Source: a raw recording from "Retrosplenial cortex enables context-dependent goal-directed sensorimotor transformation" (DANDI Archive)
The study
Thirsty head-fixed mice learn to lick for water within 1 s of a 3 ms deflection of one whisker, but only during one of two background noises, which alternate every 20 trials. The authors ask how context changes the flow of cortical activity from sensation to movement.

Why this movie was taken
It is one of many recordings in the collection, not chosen for its content. Left dorsal cortex is imaged through the cleared skull of an awake mouse; brighter jRGECO1a (mouse line inferred) means more neuronal population calcium. Single cells are not resolved. One dF/F panel, minus each pixel's 25th percentile, black -2.5% to white +12.8%; anterior right, lateral up, midline at the bottom. Top right is outside the brain and can flicker with movement. No haemodynamic, motion or bleaching correction, so blood volume also alters brightness. Clip 0 to 29.85 s; 15 raw frames (100 Hz) averaged per frame, 0.15 s each. Pink noise throughout (whisker rewarded). Whisker deflections 2.9, 11.5, 20.2 s; first licks about 4.1, 11.9, 20.6 s, each with water. Other movements are unlisted. Approximate atlas positions (x, y %): whisker S1 36,42; whisker S2 34,26; auditory 26,18; tongue/jaw S1 61,41; tongue/jaw M1 74,52; anterolateral motor 80,66; whisker M1/M2 70,81; retrosplenial 43,90.

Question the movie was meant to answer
Does cortical brightness change around whisker deflections, licks or at other times, and if so where and when?

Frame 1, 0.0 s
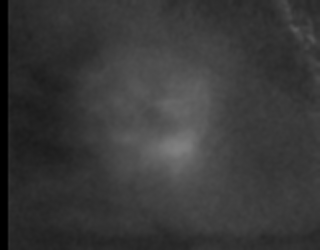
The dorsal cortex of an awake, head-fixed mouse is already active before any task event, most strongly in a patch medial and anterior to whisker S1, probably limb somatosensory cortex. That patch is around 5% above its pixels' low baseline, and a weaker rise spreads across much of the surrounding somatosensory cortex, including parts of whisker and tongue/jaw S1. The frontal motor areas, retrosplenial cortex and the posterior edge stay close to baseline.

jRGECO1a brightens when calcium enters spiking neurons, so each region reports pooled activity from cell bodies and neuropil, filtered by indicator kinetics and mixed with blood-volume changes. A whisker deflection normally reaches whisker S1 through brainstem and thalamus within tens of milliseconds, then S2 and whisker motor cortex. If the mouse treats it as a cue, tongue/jaw and anterolateral motor areas are expected to join in as it licks. Here pink noise makes the deflection worth water, and the experiment asks how that context shapes the route from sensation to action.

With the first deflection still 2.9 s away, the present pattern cannot be a response to it. It could reflect limb or postural movement, spontaneous activity or a haemodynamic fluctuation; one frame cannot separate these.

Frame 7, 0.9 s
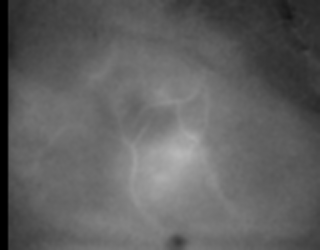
Much of the left dorsal cortex moves into a higher-activity state two seconds before the first deflection, so whisker input from the task cannot be driving it. The limb/trunk somatosensory patch, probably forelimb then hindlimb, strengthens from 0.3 s and spreads medially and backward, reaching roughly 8% by 0.9 s. A faint retrosplenial rise appears at 0.3 s; frontal motor and posterior, probably visual, cortex then climb to around 4%, mostly after 0.5 s. A pocket at the anteromedial edge of whisker S1 rises less than its surroundings.

This order would fit a spontaneous movement or postural adjustment: limb feedback recruits somatosensory cortex while arousal raises activity broadly. No movement record here confirms that.

Branching surface vessels also emerge brighter than neighbouring tissue. Vessels do not report spikes, so altered blood absorption or slight brain motion probably contributes, and the diffuse rise need not be entirely neuronal.

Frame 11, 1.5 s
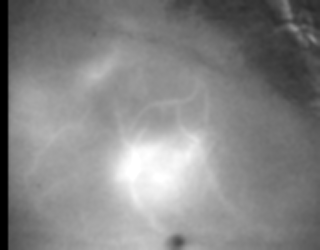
Limb and trunk somatosensory cortex now enters a strong, localized burst of activity, still 1.4 s before the whisker deflection. It climbs steeply to 1.2 s, pauses, then jumps again by 1.5 s, when part of it reaches the display ceiling near 12.8%. The strongest signal shifts from the anterior, probably forelimb, side to a posterolateral lobe, probably hindlimb/trunk. Neighbouring whisker S1 rises much less, leaving a fairly sharp border that favours body-map activity over a purely global blood change.

A second focus strengthens at the whisker S2/auditory border from about 1.1 s. It could be S2 receiving body input or auditory cortex hearing self-made sounds; steady pink noise alone would not explain its timing. Posterior, probably visual, cortex also rises, to about 6–7%, with frontal motor areas rising less.

Flicker outside the brain at 1.4–1.5 s supports movement around the second jump, perhaps stepping or a postural shift, but cannot identify it.

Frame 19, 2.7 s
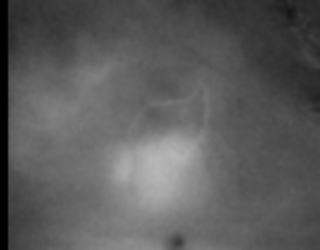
The limb/trunk burst peaks and collapses before the whisker moves, so this was a transient body-related event rather than a task response. Almost the whole patch saturates the display at 1.7 s and its core still does at 2.0 s. It then falls quickly to 2.2 s and more slowly to about 8% at 2.7 s. Decay over several hundred milliseconds would fit firing that has dropped, blurred by the time jRGECO1a takes to release calcium.

Whisker S1 declines later than the limb core. Its posterior rim holds a small focus near 8% at 2.4 s, then falls to about 4–5% by 2.7 s. No deflection has occurred, so self-generated whisking or spontaneous activity is the likelier source.

The whisker S2/auditory focus fades over the same period, supporting a shared drive such as movement. Frontal motor cortex drops to roughly 3%, while posterior, probably visual, cortex stays slightly higher. The pattern outside the brain also changes by 2.4–2.7 s, so the animal's movement or posture probably shifted.

A vessel crossing the patch turns from brighter to darker than the tissue. Delayed dilation after the burst, or slight motion, could contribute to the dimming.

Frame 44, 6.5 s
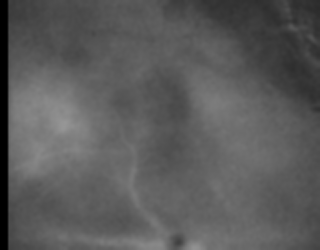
After the 2.9 s deflection, a small whisker response emerges on top of a much larger body burst. Whisker S1 brightens as a compact spot at 3.0 s, rising about 1.3% while its surroundings change little. Medial frontal cortex, just anterior to whisker M1/M2, follows, doubling from about 4% to 7.5% by 3.3 s. That order fits whisker input reaching frontal cortex, as in a related whisker task with a delayed lick (PMC8285666). The S2/auditory border brightened before the deflection, so its signal is not clearly sensory. Limb/trunk cortex climbs back to the display ceiling by 3.3 s, suggesting another body movement; its rise begins in the same 0.15 s interval as the deflection, so it could be triggered or coincidental.

The frontal rise eases to about 5% by 3.8 s and rebounds at 4.1 s, around the first lick, together with limb and retrosplenial cortex. Vessels and the pattern outside the brain change then, so brain motion probably adds to it. Limb S1 falls to about 8% by 4.5 s and 4–5% by 5.3 s. Tongue/jaw S1 shows no strong lick burst, only modest activity.

From 5.0 to 5.8 s a focus near 6% holds at the posterior rim of whisker S1, with no deflection to explain it; whisking is one possibility. By 6.5 s posterior, probably visual, cortex leads at around 6%, and limb cortex is among the dimmest regions.

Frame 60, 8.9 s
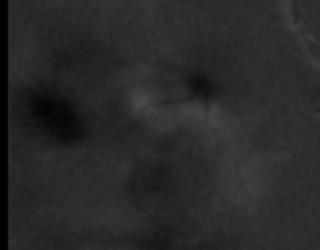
The dorsal cortex winds down into a low-activity state between trials, but regions leave the active state at different times. Posterior, probably visual, cortex still leads near 6% at 6.9 s, then falls in steps. Its medial part, beside retrosplenial cortex, drops first, around 7.4–7.5 s. The region partly recovers at 7.8 s, then its lateral part reaches the display floor (-2.5% or below) at 8.1–8.3 s, while whisker S1 beside it is less affected. Reversals within 0.3 s seem quick for vessels alone, so transient losses of firing probably contribute; delayed blood-volume increase could deepen them.

As posterior cortex falls, tongue/jaw S1 and M1 brighten to about 4–5% at 7.7 s, persist near 3–4% at 8.1 s and fade by 8.4 s. This would fit a late bout of licking or other mouth movement, though none is recorded. A brief crescent at the anteromedial edge of whisker S1 could reflect self-generated whisking, since no deflection occurs.

By 8.9 s most cortex sits near 0%, leaving a small posterior low. A dark vessel and spot near limb and tongue/jaw S1 probably reflect blood absorption or slight motion.

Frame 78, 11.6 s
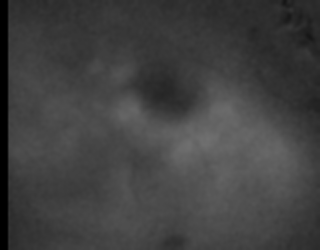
The cortex swings through a spontaneous active state, a deep trough and a recovery before whisker input can explain anything. Around 9.2–9.3 s limb/trunk, whisker S1 and retrosplenial cortex drop near the display floor, while tongue/jaw S1 and M1 rebound first. By 10.2–10.4 s posterior, probably visual, cortex, tongue/jaw areas and a patch anterior to whisker S1 (perhaps nose or lip cortex) reach about 3–6%. Whisker S1, that patch and tongue/jaw S1 then fall together to the floor at 10.8–11.0 s, while posterior cortex stays near 0%. A drop of about 8% in the patch within half a second points to a loss of firing across the face map, perhaps deepened by blood volume.

Tongue/jaw M1 and anterolateral motor cortex climb from the trough by 11.3 s, before the deflection, so part of the motor rise was already under way. Licking, whisking or arousal could drive it.

Just after the 11.5 s deflection, small foci appear at whisker S1 and near whisker S2, as expected for an evoked response; whisker S1 steps up by about 3%. Limb and frontal motor cortex also reach 3–4%, before the lick near 11.9 s, so early sensory-to-motor spread or lick preparation may add to the earlier rise. The patch anterior to whisker S1 stays low near 0%, but it has been low since the 10.8 s trough, so the deflection did not start that suppression.

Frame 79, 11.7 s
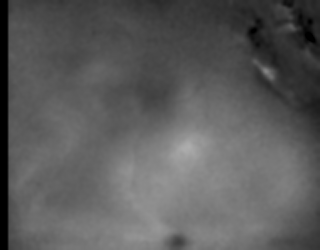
Within 0.15 s, activity spreads from the small post-deflection foci into a broad sensorimotor state, still just before the recorded lick near 11.9 s. Medial frontal cortex around whisker M1/M2 and retrosplenial cortex climb from about 2% to 5–6%, and anterolateral motor cortex also rises. The strongest focus is in limb S1, probably forelimb, at about 7–8%.

The whisker S1 focus has meanwhile lost its contrast and is now dimmer than the cortex medial to it, while the area near S2 remains only faintly raised. This would fit a brief evoked response giving way to motor and body activity. Whisker signals reaching frontal cortex, lick preparation and arousal could all contribute.

The abrupt change outside the brain shows that something is already moving, so limb feedback or a movement command is equally plausible. Faint vessel outlines also appear, so slight brain motion may contribute. The low patch anterior to whisker S1 rises to nearly 2% with the rest, so it is being lifted by the broad activation rather than held at its earlier trough.

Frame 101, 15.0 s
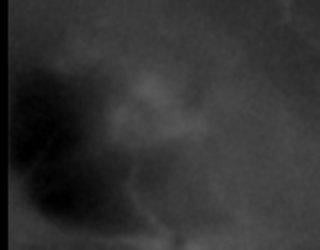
Around the lick near 11.9 s, the broad sensorimotor state breaks up into separate body maps. Tongue/jaw S1 reaches about 7% at 11.9–12.2 s, with a band running toward motor cortex, then falls to about 5% by 12.3 s. This orofacial response is clearer than in the first trial; tongue contact, jaw movement and water probably drive it. Whisker S1 and the cortex anterior to it dim meanwhile, so sustained whisker input does not explain this phase. Limb/trunk cortex takes over at 12.5 s near 5–6% and eases to about 3% by 13.4 s, perhaps a posture adjustment.

From 13.3 to 14.4 s, modest activity of 3–4% holds in the probable nose/lip patch and behind whisker S1, which would fit facial movement, while quieter signals outside the brain suggest less gross motion.

Posterior, probably visual, cortex, among the brightest areas at 14.6 s, then collapses to the display floor by 15.0 s. The fall weakens toward the midline edge, where retrosplenial cortex only drops to about 0%, and it spares the face-map arc. The same region fell at 8.1 s, so this looks like a recurring regional pause in firing, although blood-volume changes could deepen it.

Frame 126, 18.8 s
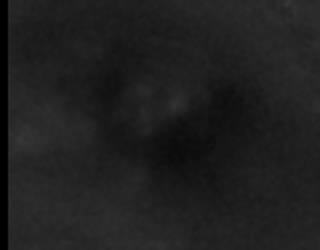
The dorsal cortex settles into a quiet, low-activity state between trials, but regions within it keep switching on and off separately. Probable visual cortex rebounds to about 1% at 15.2 s, returns to the display floor by 15.3 s, and keeps a shrinking low core to 15.9 s. It recovers to about 2% by 16.2–16.4 s, sinks again with most of the cortex at 16.8 s, then returns to about 2% by 18.0 s. Rebounds of 3% or more within one or two tenths of a second seem too fast for blood volume alone, so they strengthen the reading of regional pauses in firing.

The posterior rebound then passes forward. At 16.5 s a streak joins it to whisker S1, which flashes as a compact focus near 3%, sinks within 0.15 s and reaches about -1% by 16.8 s. No deflection occurs, so whisker S1 can produce a sharp focus spontaneously or with self-whisking. By 16.8 s the deepest low lies around tongue/jaw and limb S1. Small foci and arcs around whisker S1 at 17.6–18.1 s have no deflection to explain them either.

With little change outside the brain, slow cortical fluctuations of quiet wakefulness seem likely, though arousal was not measured. By 18.8 s most cortex is near or just below 0%, a calmer background than before the first deflection.

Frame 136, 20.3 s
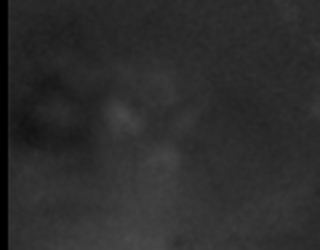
Whisker S1 now lights up as a compact focus just after the 20.2 s deflection, the cleanest candidate so far for an evoked sensory response. It reaches only about 2% against surroundings near 0–1%. A faint spot there at 19.8–20.0 s had faded to about 0% by 20.1 s, so this is a fresh rise. The calmer background and absence of change outside the brain make gross movement a less likely cause. S2 rises weakly and whisker M1/M2 shows no distinct focus yet, so any relay to motor areas before the lick near 20.6 s is still unseen. Limb S1 and retrosplenial cortex are also slightly raised, but partly were before the deflection, so ongoing activity explains some of it.

Beforehand, weak foci come and go in the probable nose/lip patch (19.1–19.2 and 19.7–20.0 s) and tongue/jaw S1 (19.4–19.8 s), probably spontaneous activity or small facial movements. Probable visual cortex fluctuates, then dips from about 1% to -1% at 20.1 s, an interval mostly before the deflection, and is already recovering slightly by 20.3 s. The dip is therefore not stimulus-driven suppression, and its speed favours changing firing over blood volume alone.

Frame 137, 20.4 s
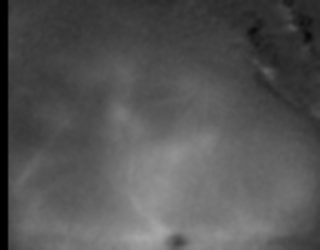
Within 0.15 s, the whisker S1 focus is joined and overtaken by a broad sensorimotor activation before the recorded lick near 20.6 s. Whisker S1 keeps rising, from about 2% to 4.5%, and still stands out locally. S2 rises almost as much, from near 0% to 3%, completing the paired S1–S2 pattern expected of whisker input; in a related whisker task, wide-field imaging shows these two foci first (PMC8285666). Medial cortex climbs further: limb S1 and retrosplenial cortex reach about 5–6%, and whisker M1/M2 and medial frontal cortex about 4–5%. Tongue/jaw areas rise to about 3%, while posterior, probably visual, cortex and the pocket anteromedial to whisker S1 stay near 2–3%.

This resembles the second trial's sequence from a calmer background, which strengthens the case that the deflection triggers it. Whisker signals reaching frontal cortex, lick preparation and arousal could all contribute, but the areas rise together at this resolution, so no relay order can be read.

Abrupt changes outside the brain show movement has begun, making limb feedback a plausible driver too; sharpened vessel outlines suggest slight brain motion adds to the brightening.

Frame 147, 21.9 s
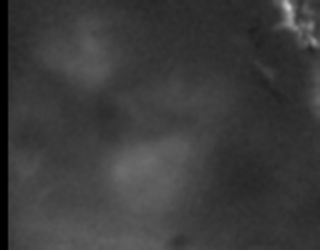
The cortex moves from broad sensorimotor activation into a strong orofacial phase as the mouse licks. In the 0.15 s that contains the recorded lick, tongue/jaw S1 jumps from about 3% to 8% as a compact focus, with a band sweeping through tongue/jaw M1 to the anterolateral rim. The clearest lick-related pattern so far, it probably combines motor commands with feedback from the tongue, jaw and water. Limb S1 peaks with it, near 8–9%, and retrosplenial cortex holds near 6–7%, so the mouth is not the only part of the body map engaged. Whisker S1 declines and no longer stands out, and whisker M1/M2 stays dimmer than the orofacial band.

The tongue/jaw focus persists above 7% to 21.2 s while frontal cortex begins to fade. Most cortex then drops steeply by 21.5 s, leaving tongue/jaw and limb S1. Vessel outlines weaken and the pattern outside the brain changes too, so slight brain displacement may exaggerate the fall.

By 21.9 s tongue/jaw S1 has largely faded, limb S1 holds near 3%, and frontal motor cortex sits near 0%. A separate auditory/S2-border focus has grown since 21.6 s, before the strong flicker outside the brain at 21.9 s; self-made sounds or body input could drive it.

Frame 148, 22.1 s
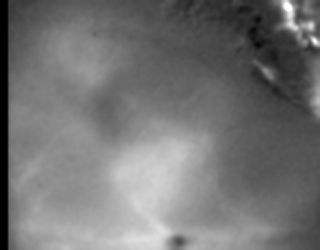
Limb S1 and medial posterior cortex, including retrosplenial, erupt together within 0.15 s, nearly two seconds after the deflection, so this is a new event rather than a whisker response. Limb S1 jumps from about 3% to 9–10%, and the retrosplenial strip reaches similar levels. The auditory/S2-border focus rises to about 6%, as does posterior, probably visual, cortex. Whisker S1 stays a relative low near 4%, and frontal motor cortex climbs only to about 2–3%.

This closely resembles the pre-deflection burst at 1.5 s, where limb S1 and the S2/auditory border also rose together. That supports a recurring body movement, perhaps a posture shift or stepping, with limb feedback plus arousal; stronger contrast outside the brain fits movement but cannot identify it.

Vessels running to the midline suddenly stand out and nearly all cortex brightens, so brain motion probably inflates the rise. The much larger limb and retrosplenial increases still suggest real regional firing.

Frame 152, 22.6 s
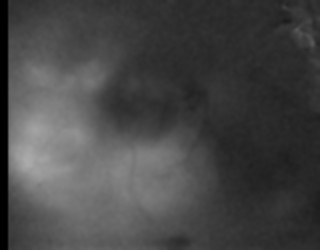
Limb S1 completes a brief burst, and the leading activity passes to posterior, probably visual, cortex. Limb S1 sharpens to about 11% at 22.2 s, holds near 10–11% at 22.4 s, then drops to about 5% by 22.6 s. The signal outside the brain shifts strongly again at 22.2 s and then settles, so a short body movement with limb feedback remains plausible. The steep fall probably combines reduced firing with rising blood absorption, since a vessel crosses the patch as a dark line.

A posterior focus emerges at 22.4 s, peaks near 9% at 22.5 s and still leads near 7–8% at 22.6 s; arousal after movement could sustain it, as posterior cortex also outlasted limb cortex in the first trial. The auditory/S2 border fades more slowly than limb S1. Whisker S1 and cortex anterior to it sink toward 0%, as does frontal motor cortex, so the state is regional.

The midline strip and vessels weaken abruptly at 22.2 s while limb S1 still rises, so brain motion inflated the medial increase seen at 22.1 s. Retrosplenial cortex nonetheless keeps about half of that rise, 5–6% against 2–3% before the event, and declines over the next half second. Real retrosplenial firing therefore probably contributed as well.

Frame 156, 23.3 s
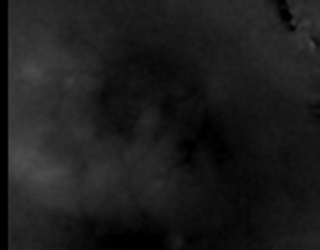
The post-movement active state now winds down across the left dorsal cortex, as firing probably falls and jRGECO1a slowly unbinds calcium. Between 22.6 and 23.3 s, posterior, probably visual, cortex slides from about 7% to 2%, limb S1 from about 5% to below 1%, and the auditory/S2 border drops with them. The decline is smooth and nearly simultaneous, which fits a shared drive such as arousal fading after a brief movement better than a separate pause in each area. Posterior cortex still leads weakly, so its earlier advantage persists.

Whisker S1 and frontal motor cortex were already quiet but sink to about -1%, and a patch at the anterior limb/tongue-jaw S1 border approaches the floor. Delayed vasodilation after the burst could deepen these lows. The retrosplenial edge also reaches the floor, mainly by 23.3 s; because it lies beside midline vessels and the pattern outside the brain shifts from 23.1 s, blood volume or slight motion may contribute there.

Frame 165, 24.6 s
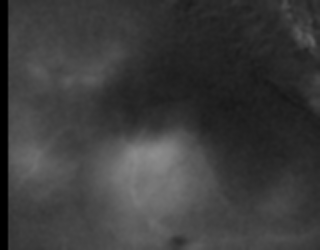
Limb/trunk S1 launches another body-map burst, more than four seconds after the deflection, so whisker input cannot explain it. It begins gently at 24.1 s, reaches about 2% at 24.3 s and 4% by 24.5 s, then climbs to 5–6% by 24.6 s with a sharp lateral border against whisker S1, which stays near 0%. The pattern outside the brain is steady through 24.3 s and changes at 24.5 s, so the first rise leads visible gross movement by only 0.15–0.3 s. It could carry a motor command, posture preparation or feedback from a limb movement too small to show there. Retrosplenial and medial posterior cortex rise with it at 24.3 s, along with vessel outlines, so a small brain movement may already have begun.

Auditory cortex had activated first, jumping to about 2–3% at 23.7 s, and its lead passes toward the S2 border by 24.6 s; a self-made sound or arousal could drive it, since the noise is steady. The probable nose/lip patch brightens briefly at 24.0–24.1 s.

The low near the retrosplenial edge lasts to 24.0 s and vanishes by 24.3 s. That is fast for blood volume alone, so returning activity, slight brain motion or both probably contribute.

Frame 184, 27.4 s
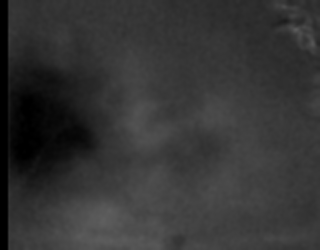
Posterior, probably visual, cortex pauses, rebounds and then falls silent, while the orofacial areas switch on briefly with no deflection. The limb S1 burst first peaks near 7% at 24.8 s, then fades to about 3% by 25.1 s and near 1% by 25.5 s, leaving a small focus in the probable nose/lip patch. A round low opens in lateral posterior cortex at 26.1 s (about -1%). By 26.6 s it has reversed, with posterior cortex near 3%.

Between 26.6 and 26.7 s posterior cortex drops by about 4%, most deeply in its medial part beside retrosplenial cortex. That part recovers within 0.15 s, sinks again at 27.2–27.3 s, and returns to about 2% by 27.4 s, just as lateral posterior cortex reaches the floor. The pauses therefore visit different parts of posterior cortex in turn, and such quick reversals favour changing firing over blood volume alone.

From 26.6 to 27.2 s a band from tongue/jaw S1 through tongue/jaw M1 holds near 3–4%. A similar pairing occurred around 7.7–8.1 s, so the two may share a state change, such as quiet licking or grooming-like mouth movement, although no lick is listed here. The signal outside the brain stays almost steady through 27.3 s, arguing against gross movement.

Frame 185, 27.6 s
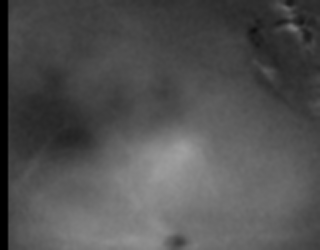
Limb S1 and the medial cortex switch on together within 0.15 s, more than seven seconds after the last deflection, so this is another self-generated event. Limb S1, probably starting in its forelimb part, jumps from about 2% to 6–7%. Retrosplenial cortex reaches about 5% and whisker M1/M2 about 4%, while whisker S1 stays near 1% and lateral cortex changes little. The abrupt change outside the brain fits a body movement, with motor commands, limb feedback and arousal all possible drivers.

Posterior, probably visual, cortex lifts off the floor to about 0% but remains the lowest area. Its pause may be ending as arousal rises, although a sharper vessel and midline spot suggest that slight brain motion adds to the brightening.

This medial pattern resembles the broad activation after the second and third deflections. Its appearance without whisker input weakens my earlier case that the deflection itself drove that stage; movement or arousal could explain much of it.

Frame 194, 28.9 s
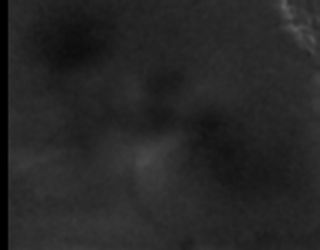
A self-generated body event peaks and adds an orofacial component, then shuts down with no whisker input. Limb S1 reaches about 10% at 27.8 s, brightest at a point that is probably forelimb S1. Tongue/jaw S1 joins as a compact focus near 6% at 27.8–27.9 s, with anterolateral motor cortex near 4–5%. A paired forelimb and mouth movement, such as grooming or an unlisted lick, would fit. The focus resembles the one during the third lick, so that pattern probably tracks mouth movement rather than the deflection.

Posterior, probably visual, cortex recovers to about 3% by 27.8 s, ending its pause, while whisker S1 becomes a sharp low near 0% by 28.1 s, plausibly spared or suppressed.

Tongue/jaw S1 fades to about 2–3% at 28.2 s and near 1% by 28.5 s, but limb S1 declines more slowly, from about 5–6% at 28.2 s to below 2% by 28.9 s, so the mouth component was briefer. Frontal motor and midline retrosplenial cortex step down by over 1% at 28.2 s as the pattern outside the brain changes, so returning brain position may exaggerate that step. Auditory cortex then sinks to about -1.5%, from reduced firing or delayed vasodilation.

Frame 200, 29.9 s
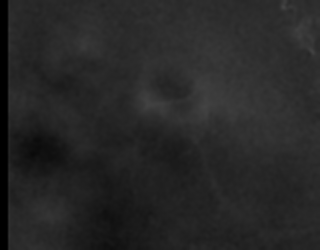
The dorsal cortex returns to quiet, patchy activity as the body event ends. Limb S1 keeps only a small focus near 1% until about 29.4 s, then fades into the background by 29.6 s, probably because firing has fallen and calcium is clearing.

Meanwhile a streak appears along the posterior edge of whisker S1 at 29.1 s and becomes a compact focus near 1% by 29.4–29.6 s, before dissolving. Activity then forms a partial ring around a low pocket anterior to whisker S1, perhaps nose/lip cortex, by 29.9 s. With no deflection, small whisker or facial movements or spontaneous activity could drive this. The focus is weaker than the one at 20.3 s and sits about 0.3 mm away from it, toward posterior cortex, so it does not reproduce the response after the deflection. It instead recalls the stronger focus at the same rim at 5.0–5.8 s, which also had no deflection.

Auditory cortex recovers to about 1% by 29.9 s as lateral posterior, probably visual, cortex dips to about -2%, another regional low. The outside signal changes only from 29.7 s, so gross movement is unlikely to explain the earlier whisker focus.

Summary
Sensory cortex maps the body, and motor cortex sends commands whose movements feed back into those maps. jRGECO1a pools the calcium from this activity over many neurons, mixed here with blood volume and brain motion. The mouse's cortex was active before any task event: limb/trunk S1 rose from 0 s and burst at 1.5–2.0 s. After the 2.9 s deflection, a small whisker S1 focus at 3.0 s came before a medial frontal rise at 3.2–3.3 s, beneath a much larger limb burst. After the 11.5 and 20.2 s deflections, small whisker S1 foci were overtaken within 0.15 s by broad sensorimotor activation before licking. Tongue/jaw S1 then reached 7–8% at 11.9–12.2 and 20.6–21.2 s, with limb S1 also active, probably from mouth and body commands, touch and water. Between trials the cortex quietened unevenly: the face map fell to the floor at 10.8–11.0 s, posterior, probably visual, cortex fell repeatedly, and whisker S1 flashed at 16.5 s with no deflection. Limb bursts returned at 22.1–22.4, 24.6–24.8 and 27.6–27.9 s without deflections, the last joined by tongue/jaw S1, before quiet, patchy activity at 29.4–29.9 s.

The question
Yes in part: brightness changes around deflections, licks and at other times. Whisker S1 shows a compact step at the same site just after all three deflections (3.0, 11.6 and 20.3 s), among the four largest such steps in the clip. The largest, at 16.5 s, had no deflection, so timing supports an evoked response more than size does. In a related task, whisker deflection evoked no clear response in calcium-insensitive mice (PMC8285666), which argues against blood alone. Limb, retrosplenial and frontal motor cortex rise before the licks, at 11.7 and 20.4 s, but motor cortex was already rising by 11.3 s, and a similar medial pattern at 27.6 s has no deflection. Tongue/jaw cortex is strongest around the second and third licks, only modest in trial one. The largest bursts, in limb S1, often occur outside trials. Three trials in one context cannot separate sensation, movement and arousal, or show a context effect.

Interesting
1. Posterior, probably visual, cortex falls to the display floor at 8.1–8.3, 15.0 and 15.3–15.8, and 27.3–27.4 s, twice as tongue/jaw areas are or have just been active. Parts of it reverse within 0.15 s, at 15.2 and 26.9 s, which favours regional pauses in firing, perhaps tied to arousal or mouth movement. The falls are clear; the cause is uncertain. Pupil and face video, haemodynamic correction and silicon-probe recordings would test it.

2. Limb S1 bursts while whisker S1 stays much lower (1.5, 22.1–22.4, 24.6 s). Around 24.3 s its rise leads the change outside the brain by only 0.15–0.3 s, with vessels already brightening, so a motor command, preparation or feedback from a small movement all remain possible. I am confident of the regional pattern, not the source. Limb tracking or EMG, plus passive limb movement, would help.

3. The auditory/S2 border rose with limb S1 at 1.5 and 22.1 s, and auditory cortex led at 23.7 s, under steady noise. Self-made sound, body input or arousal could explain this; confidence is low. A microphone, louder masking noise and tone and touch mapping could distinguish them.

